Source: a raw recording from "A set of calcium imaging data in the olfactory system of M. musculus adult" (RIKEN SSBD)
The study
In vivo two-photon GCaMP imaging of the adult mouse olfactory system, from sensory neurons to mitral/tufted (M/T) cells, comparing activity during nasal airflow and during odors at several dilutions.

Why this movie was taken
It is one of many recordings in a series on amyl acetate and valeraldehyde mixtures under periodic or continuous airflow, not chosen for what it shows. Here: olfactory bulb M/T cells (dendrites in glomeruli, inferred); GCaMP variant not recorded; mixture 'AAval' 1:100000 (from the file label; proportions unknown); periodic airflow, one artificial sniff per 0.6 s (inferred). Both panels show the same 509 x 24 µm strip, 0.66 µm per pixel. Top, gray: fluorescence, lightly smoothed. Bottom: dF/F against the mean of 41-46 s, blurred 4 µm; black no change, red +30%, yellow +80%, white +150% or more, blue -25%, cyan -50%. 188 frames, 0.106 s apart, each the mean of 3 scans, cover 41.0-60.8 s of a 315 s recording. Stimulus times are not recorded; onset of the first of six presentations, about 48 s, is inferred from other trials. No motion or bleaching correction; detector offset not subtracted. No structures are labelled.

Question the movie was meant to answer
Does M/T cell fluorescence change with the sniff cycle or around the inferred odor time, and if so where and when?

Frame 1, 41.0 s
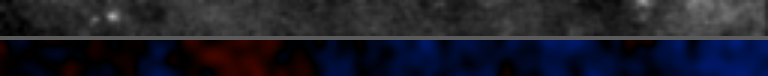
Mitral and tufted cells, the olfactory bulb's output neurons, fill this strip, probably with their apical dendritic tufts inside glomeruli. Each glomerulus gathers axons from sensory neurons carrying one receptor type. Those axons release glutamate onto the tufts, periglomerular and short-axon cells add inhibition, and the resulting depolarization lets in calcium that GCaMP reports. In other work, nasal airflow alone can drive this pathway, partly because sensory neurons respond to mechanical stimulation (PMC7378796), so each 0.6 s artificial sniff could pace calcium before any odor arrives. The experiment asks what a very dilute amyl acetate and valeraldehyde mixture adds to that rhythm.

For now the cells should be in their pre-odor state, about 7 s before the inferred onset. Resting GCaMP signal is diffuse, as expected of densely packed dendrites, with a few bright spots several micrometres wide that may be small somata or thick dendrites. Activity is uneven: one patch roughly 60 µm across, within the size range of a glomerulus, sits about 5% above its own 41–46 s mean, while much of the tissue on one side of it sits slightly below. That could mean glomeruli at different phases of a sniff or of spontaneous activity, but noise or tissue movement could also contribute, and one frame cannot show a rhythm.

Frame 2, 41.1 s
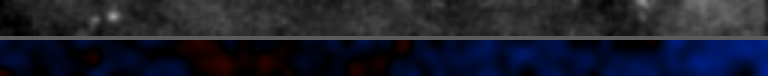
The mitral and tufted cells stay near baseline, with no new response. The glomerulus-sized patch that was modestly above its mean is still the most elevated area, but it is weaker and broken up, while tissue at the far end beyond the middle remains below its mean. Persistence of both across two frames makes pure single-frame noise less likely for the broad pattern.

If the patch reflects calcium, its dendrites are probably past a small peak: glutamate drive has dropped, pumps and exchangers are clearing calcium, and GCaMP is releasing what it bound. A tenth of a second is only about a sixth of a sniff, so a partial fall would fit, but slight tissue movement would too. The small spots that appear between these regions are no larger than the flicker elsewhere, so I would not call them activity.

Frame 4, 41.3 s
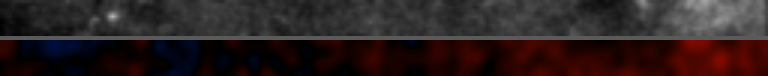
The mitral and tufted cells at the far end have swung from a trough into a rise, probably as a new volley of sensory glutamate opens calcium entry in their dendrites. Tissue about 8% below its mean at 41.1 s is about 4% above it a tenth of a second later and about 9% above it now. The rise is strongest in a bright region at least 70 µm wide, plausibly part of one glomerulus, and weaker across the neighbouring half of the strip. The patch that was elevated earlier has meanwhile slipped to around its mean, so the two areas may follow different phases.

This turns the earlier low reading into a likely trough. A rise within 0.2 s, well before the inferred odor, suits airflow-driven input, which in other work varies in timing between neurons. The bright spots hold their places, arguing against sideways movement, but axial movement remains possible, and a rhythm needs repeats.

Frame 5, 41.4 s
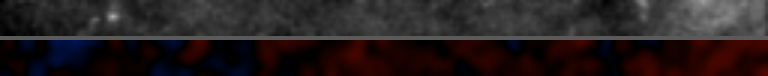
The mitral and tufted cells in the bright far-end region are probably just past a small calcium peak. Their signal has dropped from about 9% above its mean to about 5%, while the middle of the strip stays slightly raised and patchy. The rise therefore took about 0.2 s from the trough and has already turned, fast enough to fit inside one 0.6 s sniff. If this is airflow drive, the sensory glutamate volley has probably waned, perhaps helped by periglomerular inhibition, and calcium extrusion now outpaces entry. GCaMP unbinding usually lags calcium, so a fall this quick could also include noise or axial movement.

The opposite end stays slightly below its mean, so the tissue is not brightening and dimming as one. That fits glomeruli with different timing or drive, though uneven movement could do the same. A new far-end trough near 41.7 s would support sniff pacing.

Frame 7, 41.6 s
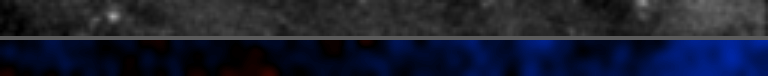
The mitral and tufted cells at the far end are probably clearing calcium between sniffs. From about 5% above its mean, their bright region fell to about 4% below it within a tenth of a second, and it is now about 11% below, lower than the trough at 41.1 s. With sensory glutamate drive presumably waning, pumps and exchangers would lower calcium and GCaMP would release what it bound. About 0.5 s separates the two lows, close to the 0.6 s sniff and to the trough predicted for 41.7 s, but the signal has not yet turned, and one cycle is not a rhythm.

The middle also slips slightly below its mean, more shallowly, while a small area toward the opposite end stays near it. That gradient suggests stronger airflow drive at the far end. Axial movement, perhaps from breathing, remains possible because the fall is quick for slower GCaMPs, but a compact spot beside the dimming region keeps about the same size and contrast, so there is no clear focus change.

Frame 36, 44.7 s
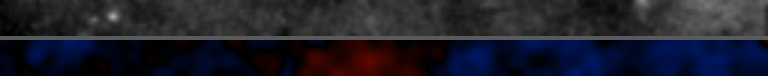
The mitral and tufted cells are still in a pre-odor state, and their fluorescence is now clearly rhythmic. In five cycles since 41.6 s, far-end dendrites dip about 10% below their mean, rise to about 8-13% above it within 0.2-0.3 s, and reach the next low 0.5-0.6 s after the previous one, with no change in resting level. The match to the 0.6 s sniff strengthens the case for airflow-paced sensory glutamate and calcium entry. In recordings of this same strip under continuous airflow the rhythm is absent, which makes the animal's own breathing an unlikely source.

Other dendrites follow their own timing. A region about 60 µm wide at the opposite end flared by up to 15-20% at 42.9-43.0 s, starting during a far-end low, and faded within about 0.3 s. A middle patch roughly 75-85 µm wide, about one glomerulus, now sits 5-8% above its mean while its far-end neighbours are low. It also rose at 43.2 s, when they were high, so it is not tied to one sniff phase. It lies about 80 µm from the patch raised at 41.0 s and is probably a different glomerulus. Such brief events could be spontaneous bursts.

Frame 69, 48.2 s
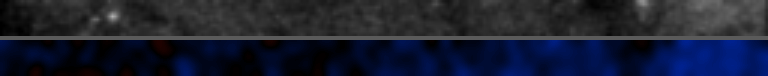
The mitral and tufted cells still look airflow-paced, with no odor effect yet. In the latest cycle the far-end dendrites leave a trough roughly 10% below their mean at 47.7 s, jump within 0.1 s, peak about 8% above it near 47.9 s, and sink to a similar low by 48.2 s. That is close to the earlier swing size, so if the mixture has left the delivery line near 48 s, it has probably not reached the receptors or is too dilute to add visible drive.

The rise spans over 200 µm, probably several glomeruli, as a shared airflow volley of glutamate would produce; the 0.2-0.3 s fall is fast for many GCaMPs, so some movement may be mixed in. The region at the opposite end, which barely follows the sniffs, flared again at 46.7 s by up to about 20% and was gone in 0.3-0.4 s. Its earlier flare began in a far-end low and this one comes at a far-end peak, so it looks like spontaneous bursting in another glomerulus rather than airflow drive. The middle patch is slightly raised from 47.3 to 47.6 s, through both a far-end peak and a low, so it has no fixed relation to the sniff.

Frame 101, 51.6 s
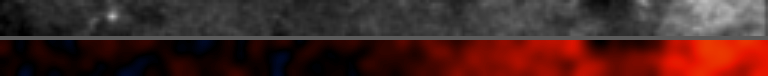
The odor has arrived: mitral and tufted cells of at least three regions fire up their calcium, in a set order. Far-end dendrites leave a normal low at 48.7 s, reach about 25% above their mean at 48.8 s and about 100% by 48.95 s, and their neighbouring region, roughly 100 µm wide, rises with them to 70-80%. About 0.15 s later a glomerulus-sized region about 65 µm wide in the opposite half, which showed almost no airflow swing, climbs to about 115% by 49.2 s. Sensory neurons tuned to the mixture probably release a large glutamate volley on the first sniff that carries it; a weaker receptor match, slower odor arrival or local inhibition could delay the third region.

The regions then part ways. The opposite-half glomerulus holds near 60% through the second sniff and is back at baseline by about 50.4 s. Far-end dendrites stay sniff-paced, with peaks of 109, 113, 77, 56 and 39%, and troughs falling from 40% to about 10%. Early on calcium is not fully cleared, or GCaMP not fully unbound, before the next volley. Fading odor, receptor adaptation or growing inhibition could cause the decline. The tissue between the main regions rises less, and the end that flared spontaneously is not excited. This selectivity and order make movement a poor explanation.

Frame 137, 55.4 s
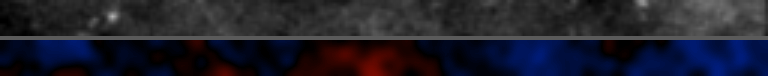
The mitral and tufted cells lose the odor-driven elevation sniff by sniff and settle back toward their airflow-paced cycle. Far-end peaks shrink from about 36% at 52.0 s through 27, 23, 17 and 20% to about 13% at 55.1 s, while troughs pass baseline near 52 s and reach about 8% below it now. The second responsive region falls from about 23% to 7% over the same sniffs. The opposite-half glomerulus, already silent, stays near its mean throughout.

Each sniff probably now carries less odor and releases less glutamate, so calcium is extruded more completely before the next. Receptor adaptation or periglomerular inhibition could have helped. That troughs recover before peaks fits a weakening pulse added to each airflow volley, and the return to baseline argues against lasting drift as the cause of the rise.

The middle patch, about 75 µm wide, is again raised, some 5-9% above its mean, while far-end cells are low. It was already up a tenth of a second earlier and was not raised at the matching low 0.6 s before, so it does not follow every sniff.

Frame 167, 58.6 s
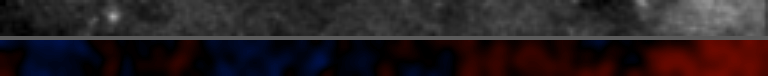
The mitral and tufted cells are back in their airflow-paced state, with at most a small residue of the odor response. Far-end peaks ease from about 18% at 55.7 s to 11-13% near 57-58 s, over troughs of about 6-9% below the mean. In the latest sniff they peak about 12% above it at 58.1 s, sink to about 8% below it at 58.4 s, and are back near 10% above it now. Their average across these sniffs is still about 4-5% above the pre-odor mean, as if a trace of odor or slow calcium lingers. Sensory glutamate release per sniff has probably come close to its airflow-only level.

The second responsive region follows in phase but at about half the size. Most of the final climb takes about 0.1 s, while the fall takes about 0.3 s, as expected if calcium enters quickly and clears more slowly, though rhythmic axial movement could still contribute.

The middle patch stays near its mean through the latest far-end low, but it was raised by 5-7% at 55.8 s and 57.4-57.6 s, mostly while far-end cells were high. Spontaneous activity on its own slower time course fits better than a separate sniff phase.

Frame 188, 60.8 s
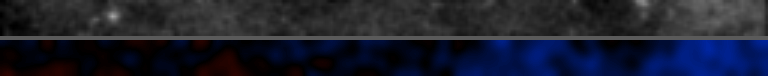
The mitral and tufted cells finish this stretch still paced by airflow, with no renewed odor response. Far-end dendrites sit about 9% below their mean at 60.2 s, make most of their climb between 60.3 and 60.4 s, peak about 9% above it by 60.5 s, and are down about 11% by 60.8 s. This 0.6 s cycle now matches the pre-odor swing, and the average level has nearly come back to its mean, so the brief odor elevation has left no obvious lasting change in calcium entry or clearance. The second responsive region keeps the same phase.

The last 50-60 µm at the opposite end, not excited by odor, rises from about 5% below its mean to about 6% above it at 60.4 s. This once coincides with the sniff, but that region does not swing reliably from cycle to cycle, so it is more likely one of its own small spontaneous rises than airflow drive. The glomerulus beside it, which answered the odor strongly, stays near its mean. Airflow therefore drives fewer of these regions than the odor does. The compact spot beside the far-end region looks alike in the low and at the next peak, giving no sign of a focus change.

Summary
Mitral and tufted cells relay sensory input from olfactory bulb glomeruli. Sensory axons release glutamate onto their dendrites, calcium enters, and GCaMP reports it. Before odor (41.0 to about 48.7 s), far-end dendrites cycled about 10% below and above their mean every 0.6 s, matching the artificial sniff. A neighbouring region did so at half the size, and the opposite half hardly at all, apart from brief flares at its end at 42.9 and 46.7 s.

Odor responses began at about 48.8 s. Far-end dendrites passed 100% by 48.95 s and their neighbour reached 70-80%. About 0.15 s later a third, glomerulus-sized region in the opposite half rose to about 115%. It was back at baseline by about 50.4 s. The far-end and neighbouring regions answered each later sniff more weakly: far-end peaks fell from 113% at 49.6 s to 36% at 52.0 s and 13% at 55.1 s, and troughs reached baseline near 52 s. Odor probably increased glutamate release from tuned sensory axons, then faded. Airflow-paced cycling continued to 60.8 s.

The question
Yes, on both counts, with limits on cause. The odor part is clear: onset about 48.8 s, close to the inferred 48 s, in three regions, lasting about 1.5 s in one and about 4-6 s in the others. Its size, selectivity and order make movement a poor explanation, and a recording with the reversed mixture label gives the same regions and order. The label cannot say which component drove it.

Fluorescence also changes at the sniff period, in the far-end and neighbouring regions. In two recordings of the same strip under continuous airflow this swing is about twenty times smaller, so it follows the airflow pulses and not the heartbeat or the animal's own breathing. It is largest where the late odor response is largest and nearly absent in the third region, lateral shifts are tiny, and a compact spot keeps its shape. Calcium is therefore the likelier source, though axial movement caused by the air pulses cannot be excluded. In other work responses to clean air are uncommon, seen in about a tenth of superficial tufted cells and no mitral cells tested (PMC6597857), so the far end may be a favoured minority.

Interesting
First, glomeruli differ in timing. The third region lags by 0.11-0.16 s in this recording and in three related ones. It answers strongly at first and then drops out while the far end keeps responding. A receptor with lower sensitivity to the mixture, recruited only while odor is strongest, would fit; so would local inhibition. Imaging sensory terminals alongside mitral/tufted cells, across dilutions, would separate these.

Second, the decline probably reflects a short odor pulse more than adaptation. Under continuous airflow the response shows two peaks, drops steeply by about 50 s and has nearly gone by 51-53 s, when the periodic recordings still average about 20% above baseline. Intermittent airflow may clear odor more slowly. Peripheral adaptation is known after 30 s of odor (PMC4585128), so it may contribute here, but nothing in this movie requires it. Recording odor concentration in the nose would test this.

Third, odor enlarges the sniff swing beyond a simple scaling of brightness. As a fraction of total fluorescence it grows from about 0.2 before odor to 0.4-0.5 on the first odor sniffs, then returns to 0.2 by about 55 s. Movement multiplying a brighter signal would keep the fraction constant, so calcium itself probably swings more. The unsubtracted detector offset makes the exact fractions uncertain.

Fourth, a middle patch and the opposite end show brief rises of 5-20% that fall in either phase of the sniff, which suggests spontaneous bursts. Their source is not identified. Sniff-triggered averages over the whole recording would confirm that they are not airflow-driven.

